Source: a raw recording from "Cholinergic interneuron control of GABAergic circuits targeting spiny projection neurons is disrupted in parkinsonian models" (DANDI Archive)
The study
The authors ask how striatal cholinergic interneurons, which release acetylcholine, act on GABAergic interneurons that regulate spiny projection neurons, and compare this circuit in control mice and mouse models of Parkinson's disease.

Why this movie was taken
It is one of many repeated trials, collected to compare electrically evoked acetylcholine release between groups; it was not chosen for what it shows. Filmed is striatum in a live 280 µm sagittal slice from a male C57BL/6 Parkinson's-model mouse (keyword: dopamine depletion; mouse 1, slice 1, field 2, trial 3). The session name includes "none", probably meaning no drug, but the treatment table is not given. Two-photon imaging at 920 nm shows GRAB-ACh3.0, a membrane sensor that brightens when it binds extracellular acetylcholine. Left: fluorescence, fixed contrast. Right: dF/F against the 3 s before the pulse, black -20% to white +150%. The disc is 50 µm across; corners and central dot are unscanned. The clip has 240 frames over 0 to 12.28 s, about 51 ms apart. One electrical pulse is logged at 4.95 s, from a bipolar electrode outside the field. Frames are smoothed in time over three frames and in space, blurring rapid onset and fine detail; flicker is photon noise. Motion and bleaching are uncorrected. The original's last 40 frames are omitted.

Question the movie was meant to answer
Does the acetylcholine sensor signal change around the pulse in this field and, if so, when, where, how strongly and for how long?

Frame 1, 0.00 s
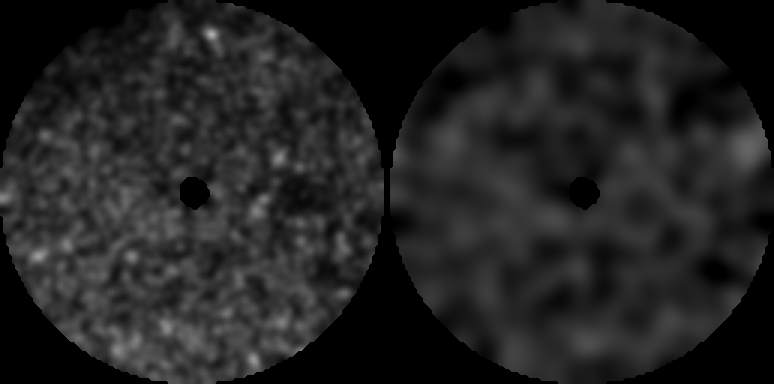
The striatal neuropil here is at rest, about 5 s before the pulse, with acetylcholine near its baseline level. The dF/F map averages only about 5% above zero with no structure, and its faint patches are the size expected from smoothed photon noise, so they need not be local release. Zero here means no change from the pre-pulse average; it does not mean acetylcholine is absent.

Cholinergic interneurons are only a few percent of striatal neurons, but their axons branch densely and carry many release sites. In slices many fire spontaneously, and acetylcholinesterase clears what they release quickly. GRAB-ACh3.0, built on a muscarinic receptor, reports the acetylcholine reaching the membranes that carry it. Its grainy signal fills the field, as expected for fine processes packed together; the darker gap to the right of centre could be an unlabelled soma, vessel or fibre bundle.

The pulse should depolarise axons near the electrode and make cholinergic terminals release together. Stimulation can also recruit dopamine and glutamate fibres. Dopamine normally restrains these interneurons through D2 receptors, so its loss in this model may alter release, though one trial cannot show that. What the trial can show is how large, widespread and lasting the evoked acetylcholine signal is.

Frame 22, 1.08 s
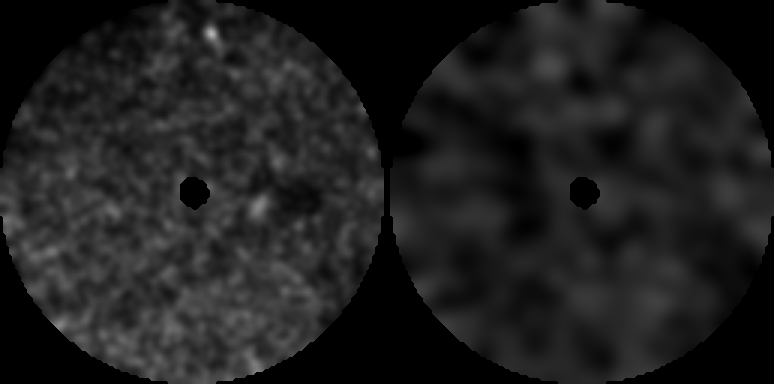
The striatal neuropil stays at rest through this first second, with no acetylcholine rise that stands out from noise. Faint dF/F patches appear and vanish in different places within a few frames, and none grows, spreads or recurs at one site, which supports the earlier reading that they are photon noise. The whole field does dim slightly, from about 5% to 2% above the pre-pulse average. Other fields in this study, from control and model mice, start 2 to 5% high too, so early bleaching is likelier than falling acetylcholine.

If cholinergic interneurons are firing spontaneously here, their scattered release and rapid breakdown by acetylcholinesterase would probably give a nearly steady level that this map subtracts away. The signal therefore cannot distinguish tonic release from silence; it shows only that no large, synchronous release crosses the field.

The dark gap and the brighter spots beside it and near the upper edge keep their positions, so they are lasting tissue features rather than acetylcholine events. Sensor-rich membrane or autofluorescent material could make the spots. The tissue also shows no obvious drift, which helps make later changes interpretable.

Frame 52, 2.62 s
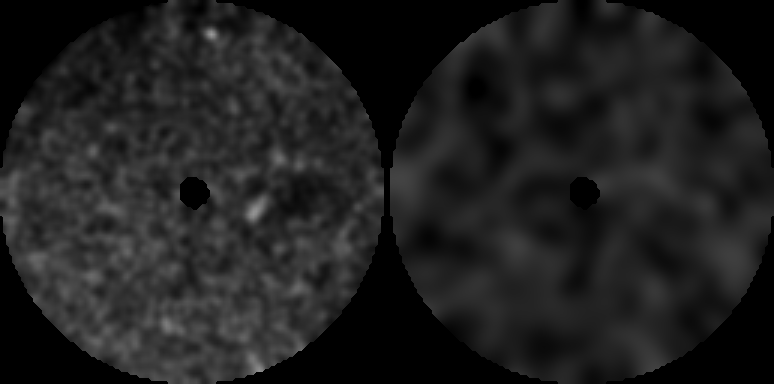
The striatal neuropil remains at rest, with no synchronous acetylcholine release before the pulse. The strongest fluctuation, a patch at the upper-left margin near 1.6 s, is gone a quarter of a second later and does not spread inward. Resting sensor fluorescence is dim there, so a few extra photons make a large fractional change. Noise is the likelier explanation, although a brief local release event cannot be excluded from one occurrence.

From about 1.95 s the tissue is inside the window that defines zero, so its average from here until the pulse is zero by construction, though it could still slope within that window. The earlier frames lie outside it and sit about 3% higher, so the signal is settling slightly rather than perfectly steady. The same small early decline in other fields of the study, control included, points to mild bleaching rather than falling acetylcholine. Any ongoing release by the interneurons is probably balanced by acetylcholinesterase, leaving a nearly steady starting point for the evoked response.

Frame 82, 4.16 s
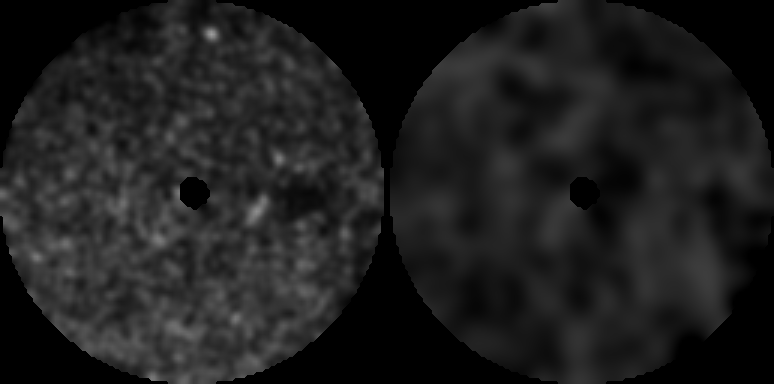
The striatal neuropil is still at rest less than a second before the pulse, and no acetylcholine rise spreads or persists. The clearest fluctuation, beside the unscanned centre at 3.90 s, has gone by 4.16 s. It borders missing pixels, where smoothing is less reliable, so noise is likelier than release from a nearby varicosity.

The field-wide signal slips by less than 1% per second across the baseline window, slower than in the first second. Acetylcholine tone, sensor brightness and focus are therefore close to steady, with perhaps a little bleaching.

Any cholinergic interneurons firing now are probably doing so out of step, with acetylcholinesterase removing each small release before it builds up. Synchronous firing of many axons should lift the signal across the field, and that has not happened spontaneously in the frames so far.

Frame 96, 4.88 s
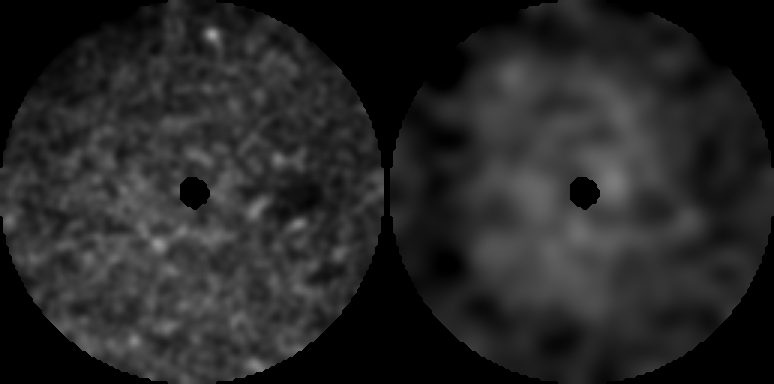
Cholinergic axons have very probably just released acetylcholine together in response to the pulse. The sensor stays at baseline through 4.78 s, then at 4.88 s it brightens across the middle of the field, by roughly 20 to 40% and more beside the unscanned centre. This is far broader than any earlier fluctuation, and the fluorescence itself brightens there too.

The rise appears just before the logged 4.95 s because three-frame smoothing mixes in the next frame, during which the pulse falls. It therefore is not evidence of spontaneous release, and its size is diluted. The quiet rim is also suspect: if the disc is scanned in a spiral from the edge inward, the rim was read before the pulse and the centre after it, so this need not be a central release site spreading outward.

The speed fits axons being excited directly and their vesicles fusing within milliseconds, although recruitment through glutamate fibres could contribute.

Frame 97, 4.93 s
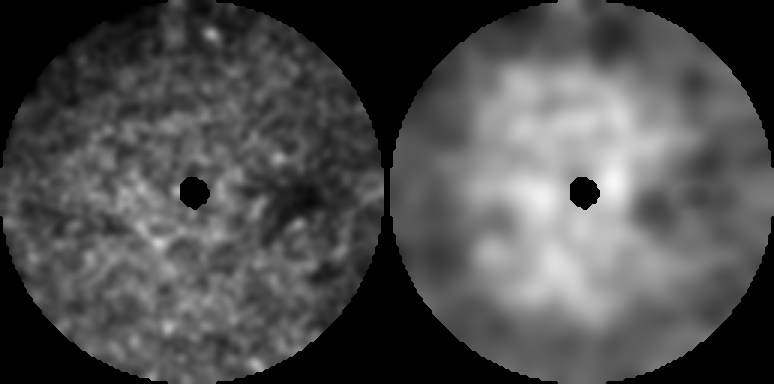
Cholinergic axons throughout the field have now released acetylcholine, and the sensor's signal has climbed steeply in one frame. The central neuropil goes from roughly 30-40% to about 80-120% above baseline, with patches beside the unscanned centre near the top of the scale. The rim rises too, from near zero to roughly 30-50%, so release is not confined to the centre.

The rim now resembles the centre one frame earlier. That lag fits an edge-to-centre scan interrupted by the pulse and smoothed over three frames, so it supports the scan explanation over acetylcholine spreading outward; the rim should catch up next.

The weakest change is at the bright spot near the upper edge, about 15%. The gap right of centre and the bright spot on its inner side reach only about 35%, less than other neuropil the same distance from the centre. The gap probably holds a soma, vessel or fibre bundle with little sensor membrane, while the spots may be bright for reasons other than responsive sensor. Elsewhere, dense release sites and diffusion probably merge into one broad rise, as acetylcholine arrives faster than acetylcholinesterase can remove it.

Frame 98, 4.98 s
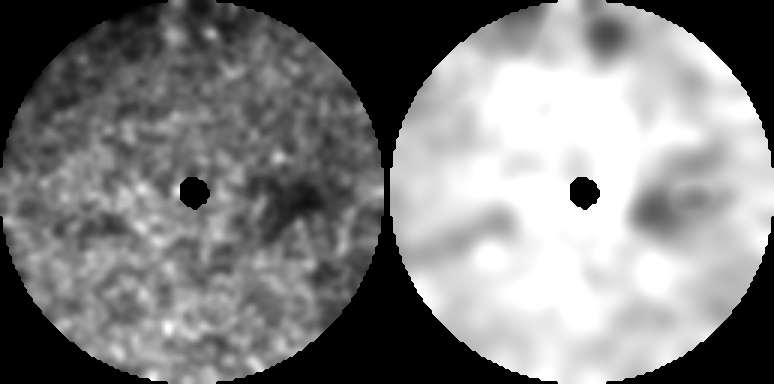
Acetylcholine has now reached sensor across almost the whole field, within about one frame of the logged pulse. The central neuropil is close to the map's +150% ceiling, and the unclipped fluorescence puts its average near 145%, while most of the rim has jumped from roughly 30-50% to 100-130%. This rapid catch-up was predicted by the scan-order explanation and argues against a slow wave of diffusion from the centre. Cholinergic axons probably released nearly together at many sites.

With the neuropil lit, weakly responding structures stand out. The weak patch right of centre reaches only about 40-50% at its core, which lies over the bright spot on the gap's inner side; the gap itself changes more, about 70% on the map. A dim band running inward from the left rim also lags, as expected if a soma, vessel or fibre bundle excludes sensor-bearing membrane.

The bright spot near the upper edge rises by only about 30-40%. Both spots are therefore probably autofluorescence or sensor trapped inside a cell, rather than dense responsive membrane.

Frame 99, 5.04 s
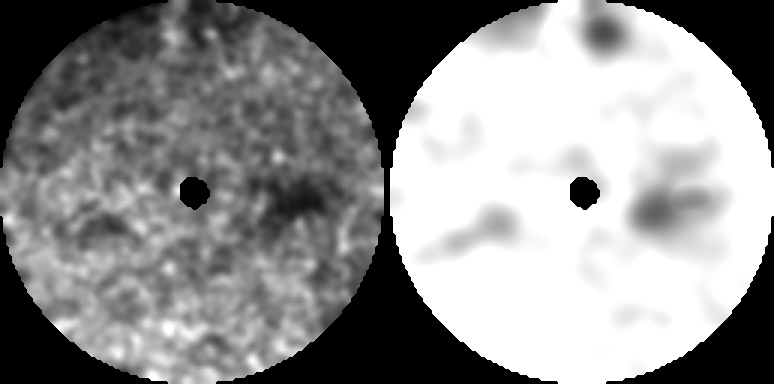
Acetylcholine now holds the sensor strongly activated across nearly the whole field about 0.1 s after the pulse. The map is at its +150% ceiling over about two-thirds of the tissue, but the fluorescence itself is not clipped and shows the field averaging about 150% above baseline, with the rim near 160%. This is the highest field-wide level so far. The rim's climb over three frames, from about 40% to 120% to 160%, is close to what three-frame smoothing would make of an abrupt rise that then persists. Most of the response therefore probably developed within about one frame of the pulse.

Immediately around the unscanned centre the signal has already slipped slightly below the previous frame. If that tissue is scanned last, it is the first place to show clearance, but the change is small for such a noisy area. Acetylcholinesterase may already be cutting free acetylcholine, because the sensor probably unbinds more slowly than the enzyme works.

The patch at the gap's inner side, the band at left and the upper spot still respond least. Their persistence fits structures with little responsive sensor rather than sites acetylcholine reaches late.

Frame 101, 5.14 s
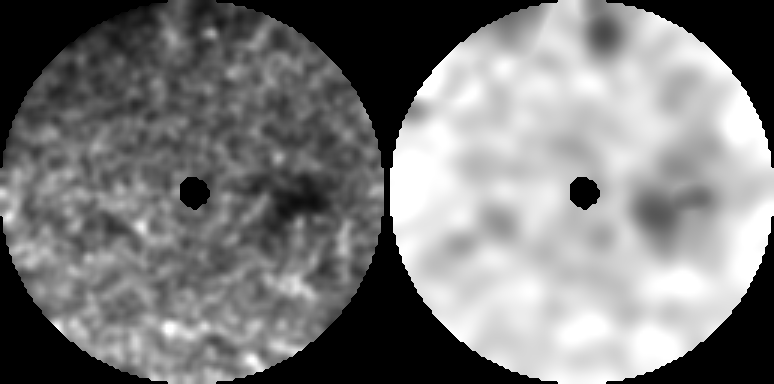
Acetylcholine signalling has passed its peak and begun to fall within about 0.2 s of the pulse. Much of the neuropil has dropped to roughly 110-135% in two frames, from a field average near 150%, and its fluorescence dims as well. The slight dip around the centre at 5.04 s was probably the start of this decline.

Release has probably ended or slowed sharply, so acetylcholinesterase and diffusion now remove acetylcholine faster than terminals supply it. Sensor unbinding delays what we see, so free acetylcholine has probably fallen further than the signal. Bleaching is an unlikely cause after the nearly steady baseline.

The centre drops first, to about 110%, while the left rim and parts of the right and lower rim stay near the ceiling. Edge-to-centre scanning probably explains much of this, since the rim's average of about 134% is close to what the centre showed one frame earlier. The weak patch at the gap's inner side falls too, from about 55% to 45%, so even its small response follows the same time course, perhaps as light from surrounding neuropil.

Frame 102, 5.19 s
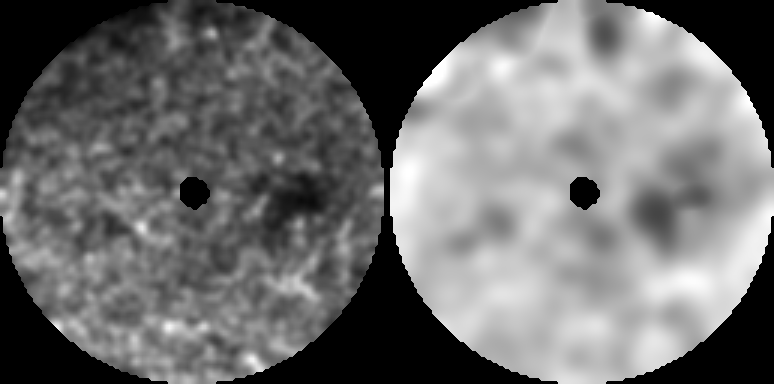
Acetylcholine clearance now dominates across almost the whole field. The sensor signal in much of the central neuropil falls from roughly 110-135% to about 90-110% in one frame, and the lower rim has left the map's ceiling. With no sign of renewed release, acetylcholinesterase and diffusion are probably emptying the extracellular space, while the sensor's unbinding may set some of the visible pace. If this rate held, the signal would halve in roughly 0.2 s, but one smoothed step gives only a crude estimate.

The rim averages about 114%, close to the centre's 110% one frame earlier, so most of its lag fits being read earlier in each scan. The left rim, at about 125%, is a little higher than scan order alone predicts, which could mean a slightly larger local response.

Weaker patches around the centre keep their places. They may be small structures with little responsive membrane, although consecutive smoothed frames share data, so their persistence is weak evidence.

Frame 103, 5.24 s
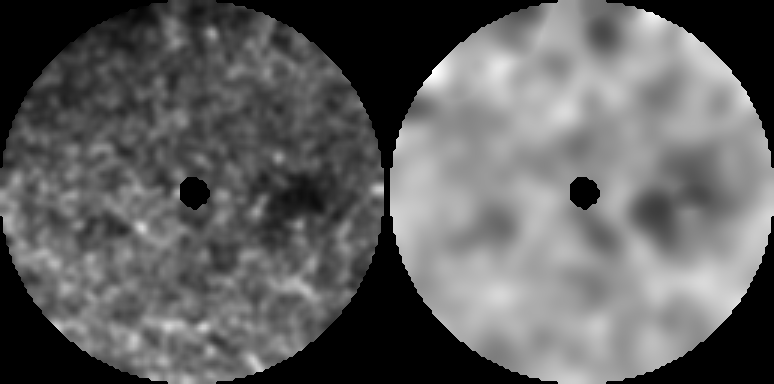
Acetylcholine clearance continues across the whole field. The sensor signal in much of the central neuropil slips from roughly 90-110% to 80-95%, while the left rim drops to about 100%. A fall this steep gives no support for slower local clearance at the edge. The rim again matches the centre one frame earlier, so acetylcholinesterase and diffusion are probably working at similar rates throughout, with scan order accounting for most of the offset.

One patch at the upper-left margin stays at the ceiling. It lies where resting fluorescence is dim and the baseline ratio flickered at 1.6 s, so noise probably inflates it; it is poor evidence for lingering acetylcholine.

The weak patch over the bright spot at the gap's inner side is down to about 20-30% in its core, below the gap itself at about 40%. The weak patch left of and below centre also matches a dim area in the fluorescence, which strengthens the idea of a small structure with little responsive membrane.

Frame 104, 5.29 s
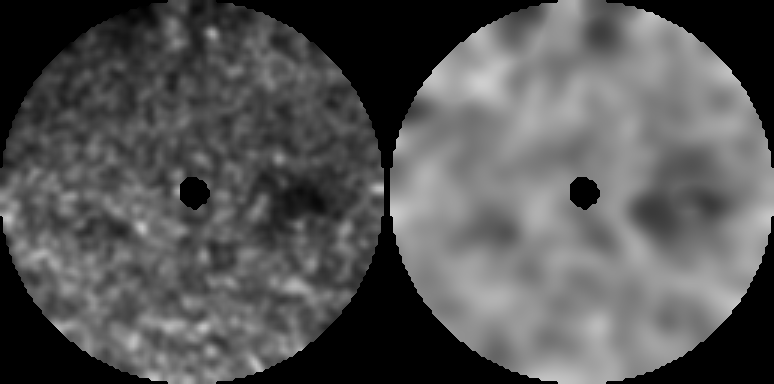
The neuropil keeps clearing acetylcholine at a steady fractional rate. The central sensor signal drops from roughly 80-95% to about 70% above baseline, and the left rim from about 100% to 80%. Each frame since 5.14 s has removed roughly a sixth of the remaining signal, which fits a near-exponential decay with a half-time of about 0.2 s, close to my first crude estimate. There is no plateau or rebound that would suggest a second round of release. Acetylcholinesterase has probably already removed most of the free transmitter, so much of this pace may be the sensor letting go of what it bound.

The rim and centre are converging in absolute terms, as expected when a fixed delay separates two decaying signals. The upper-left margin patch has also left the ceiling, as expected if noise inflated it.

The weak region around the gap stays near 20-35%, and the weak patch left of and below centre keeps its place at about 50%, consistent with structures poor in responsive sensor.

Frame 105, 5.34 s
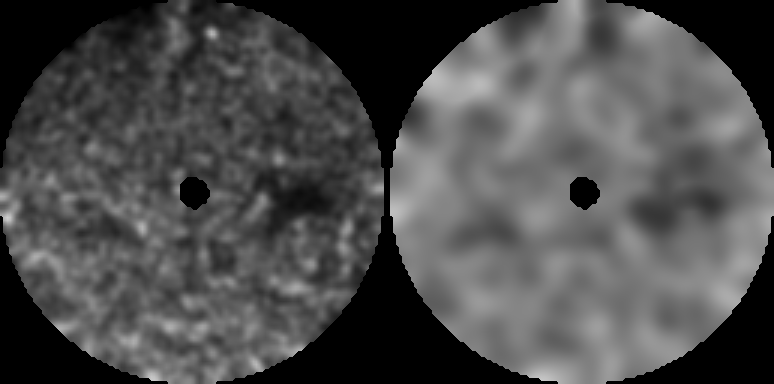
The neuropil has now lost about half of the acetylcholine signal it carried at 5.14 s. The central sensor response slips from about 70% to 55-60% above baseline in this frame, compared with roughly 110% 0.2 s ago. That supports the half-time of about 0.2 s directly. The fall remains smooth and field-wide, so nothing suggests renewed release.

The trace alone cannot say whether acetylcholinesterase or sensor unbinding sets this pace. In other striatal slices, a drug that inhibits acetylcholinesterase lengthened the decay of this same sensor without changing its single-pulse peak (PMC13449880), so the enzyme probably helps set it here too.

The left rim is still slightly higher, at about 70%, but falls with the centre. The map also looks patchier, with new weak spots above the centre. These are no larger than frame-to-frame noise, so they are not evidence of local differences in clearance. The weak core at the gap's inner side changes little, at about 20%.

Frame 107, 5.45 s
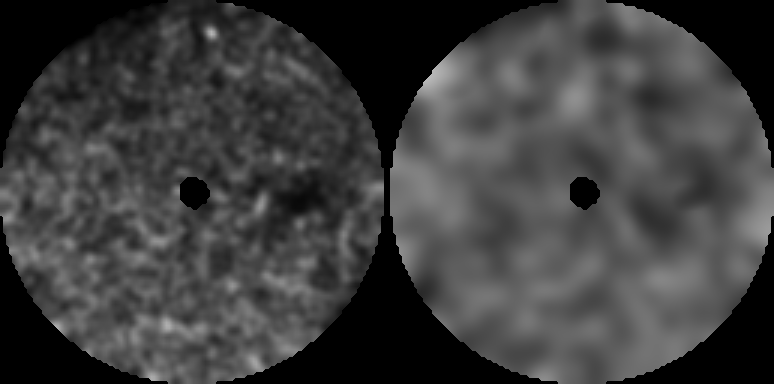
The neuropil continues to clear acetylcholine, with no new release slowing the fall. The central sensor signal drops from roughly 55-60% to 35-45% above baseline over 0.1 s, about a third of what the response carried at 5.14 s. That keeps the half-time near 0.2 s, so the decay still looks like a single exponential, without a slow tail so far. One pulse therefore seems to produce one brief burst; in other striatal work, muscarinic autoreceptors and a pause in interneuron firing limit further release, but this trace cannot test either.

The left rim remains slightly higher, at about 50%, while falling with the rest. The weak patch left of and below centre now barely stands out, as expected when the surrounding response shrinks toward the noise. The weak core at the gap's inner side, at about 15%, and the upper spot stay weak. The upper-left margin patch holds near 100% while everything else falls, which fits noise in dim tissue better than local release.

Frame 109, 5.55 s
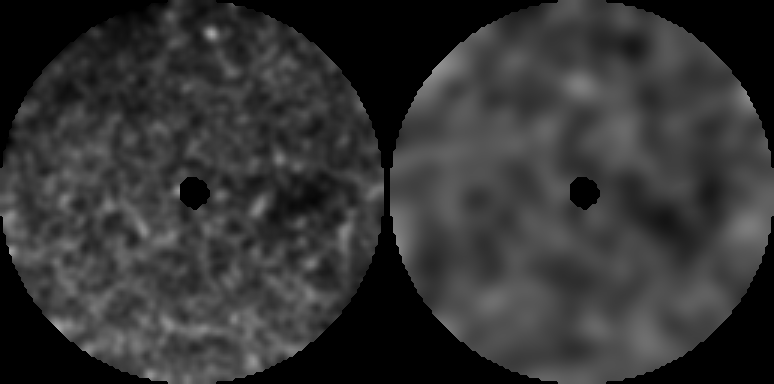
The neuropil keeps returning toward resting acetylcholine, about 0.6 s after the pulse. The central sensor signal slips from roughly 35-45% to 25-30% above baseline over 0.1 s, nearly a quarter of its level at 5.14 s. The half-time is still near 0.2 s, with no slow tail or second rise, so terminals are probably adding little beyond their resting output while acetylcholinesterase, diffusion and sensor unbinding finish the decay.

The core of the weak region right of centre is now near zero. It overlaps the dark gap but extends below and to its left, so part of it may be noise or poorly responsive tissue beside the gap, rather than neuropil that cleared sooner. The left rim, at about 30%, has merged with the centre, and the upper-left margin patch is fading too.

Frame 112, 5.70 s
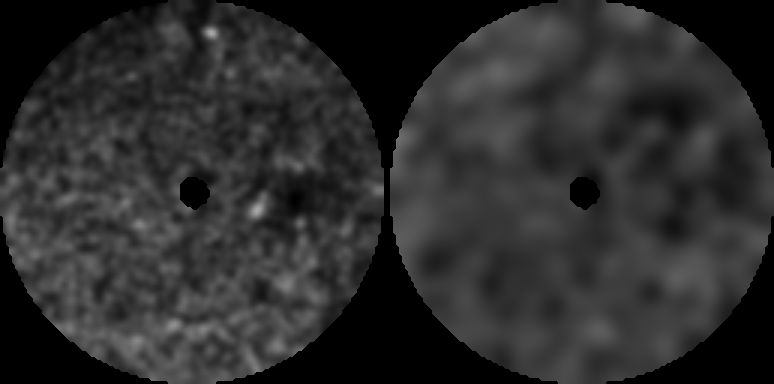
The neuropil has nearly finished returning to resting acetylcholine about 0.75 s after the pulse. The central sensor signal slips from roughly 27-35% to 15-22% above baseline over 0.15 s, which keeps the half-time near 0.2 s. The decay still shows no clear slow tail or second rise, so the evoked release behaves as one brief burst. Acetylcholinesterase and diffusion have probably removed most of the extra transmitter, leaving the sensor to release what it still holds.

The remaining response is now close to the noise. New patches at or slightly below baseline appear above and to the right of centre, in neuropil that responded strongly earlier, but they change shape between frames and do not show faster local clearance or a drop below resting tone. The weak region below the gap also breaks up, so its extension at 5.55 s was probably noise. The upper-left margin patch has merged with its surroundings, arguing against lasting acetylcholine there.

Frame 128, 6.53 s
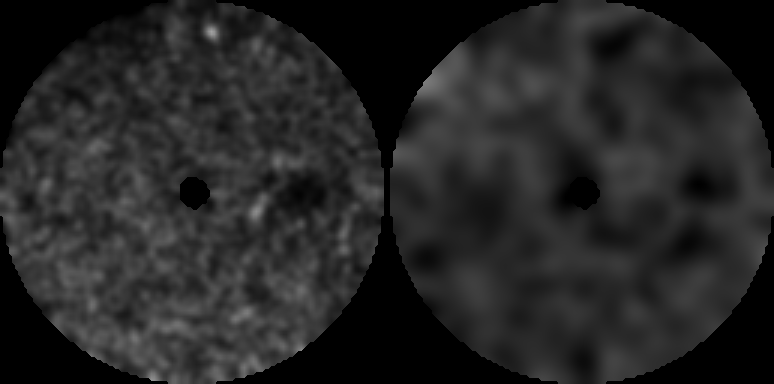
The neuropil has shed most of the acetylcholine signal but has not fully returned to rest about 1.6 s after the pulse. The sensor signal slips from roughly 15-22% to about 10% above baseline by 5.9 s, then stops falling: the field averages about 10% until 6.4 s and 9% at 6.53 s. A 0.2 s half-time would leave almost nothing by now, and this residue is many times the whole-field flicker before the pulse, so a slow tail follows the fast decay. It tends to be larger where the evoked response was larger, which favours acetylcholine or bound sensor over a uniform brightness shift. Other fields from this study, with smaller responses, are within about 3% of baseline at this stage. Lingering acetylcholine, slow unbinding or renewed unsynchronised release could cause it.

No sharp second rise appears, and the field shows no dip below baseline. A pause in interneuron firing could lower resting acetylcholine, but the tail would hide a small drop; such pauses are also reported absent after chronic dopamine lesions (PMC12187130). A pause is neither shown nor excluded.

The upper-left margin patch flickers back in dim tissue, and dark patches at the gap and beside the unscanned centre change between frames, so none is good evidence of local release or faster clearance.

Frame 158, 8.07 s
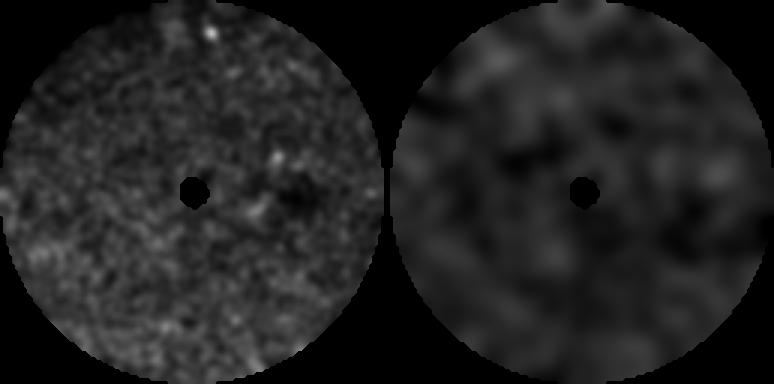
Acetylcholine in one part of the neuropil probably rises briefly a second time, while the slow tail fades elsewhere. Around 7.1 s, tissue between the gap and the upper-right rim climbs from about 5% to 20% above baseline within 0.1 s, then sinks back by about 7.5 s. The patch is roughly 15 µm across, several times its own noise, and the remaining field stays near 7-8% throughout. The gap and spots do not shift, so movement is unlikely. A few cholinergic axons, or one branching arbor, probably fired spontaneously here, though a single event does not prove it. It is far weaker than the evoked burst and does not cross the field.

Outside that event, the tail declines slowly, from about 9% at 6.53 s to 4-5% at 8.07 s. The fast decay predicts none of this residue. Slow bleaching would lower the signal, so it cannot produce the tail, though a baseline or focus offset could contribute.

The whole field does not sink below baseline, though a modest pause in interneuron firing could still be hidden. The dim tissue inside the upper-left margin is faintly raised in most of these frames; noise or a small offset magnified by low resting fluorescence is likelier than lingering acetylcholine there.

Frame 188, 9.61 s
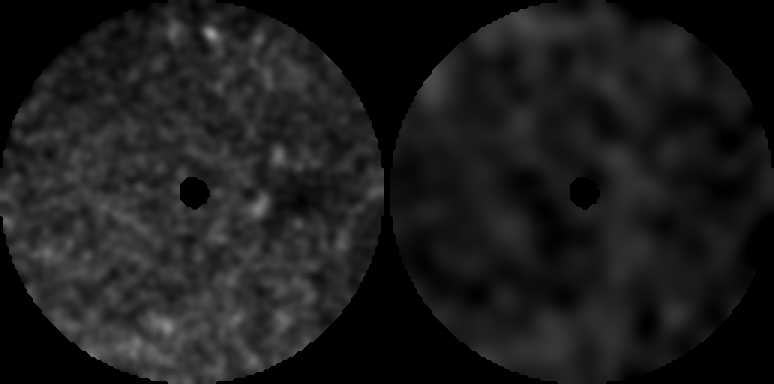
The neuropil finally reaches resting acetylcholine in this interval, about 4.5 s after the pulse, with no second synchronous release. The sensor signal holds about 4% above baseline until roughly 9 s, crosses zero near 9.3 s and lies 2-3% below it at 9.61 s. The end of the slow tail, added to mild bleaching, would explain this: other fields of this study also settle a few percent below baseline. It does not show a pause in interneuron firing. In other striatal work such pauses last about 0.2 s in behaving animals (PMC5670143) and 0.6-0.7 s after one or two spikes in slices (PMC12187130), so one would probably have fallen earlier, beneath the decaying response.

A slight rise toward the lower left near 8.9 s is close to noise. The upper-left margin is again faintly raised at 8.58, 9.35 and 9.61 s while the rest settles; in such dim tissue, noise or a small offset is likelier than lingering acetylcholine. The gap and bright spots hold their places, so large tissue movement does not explain the return to baseline.

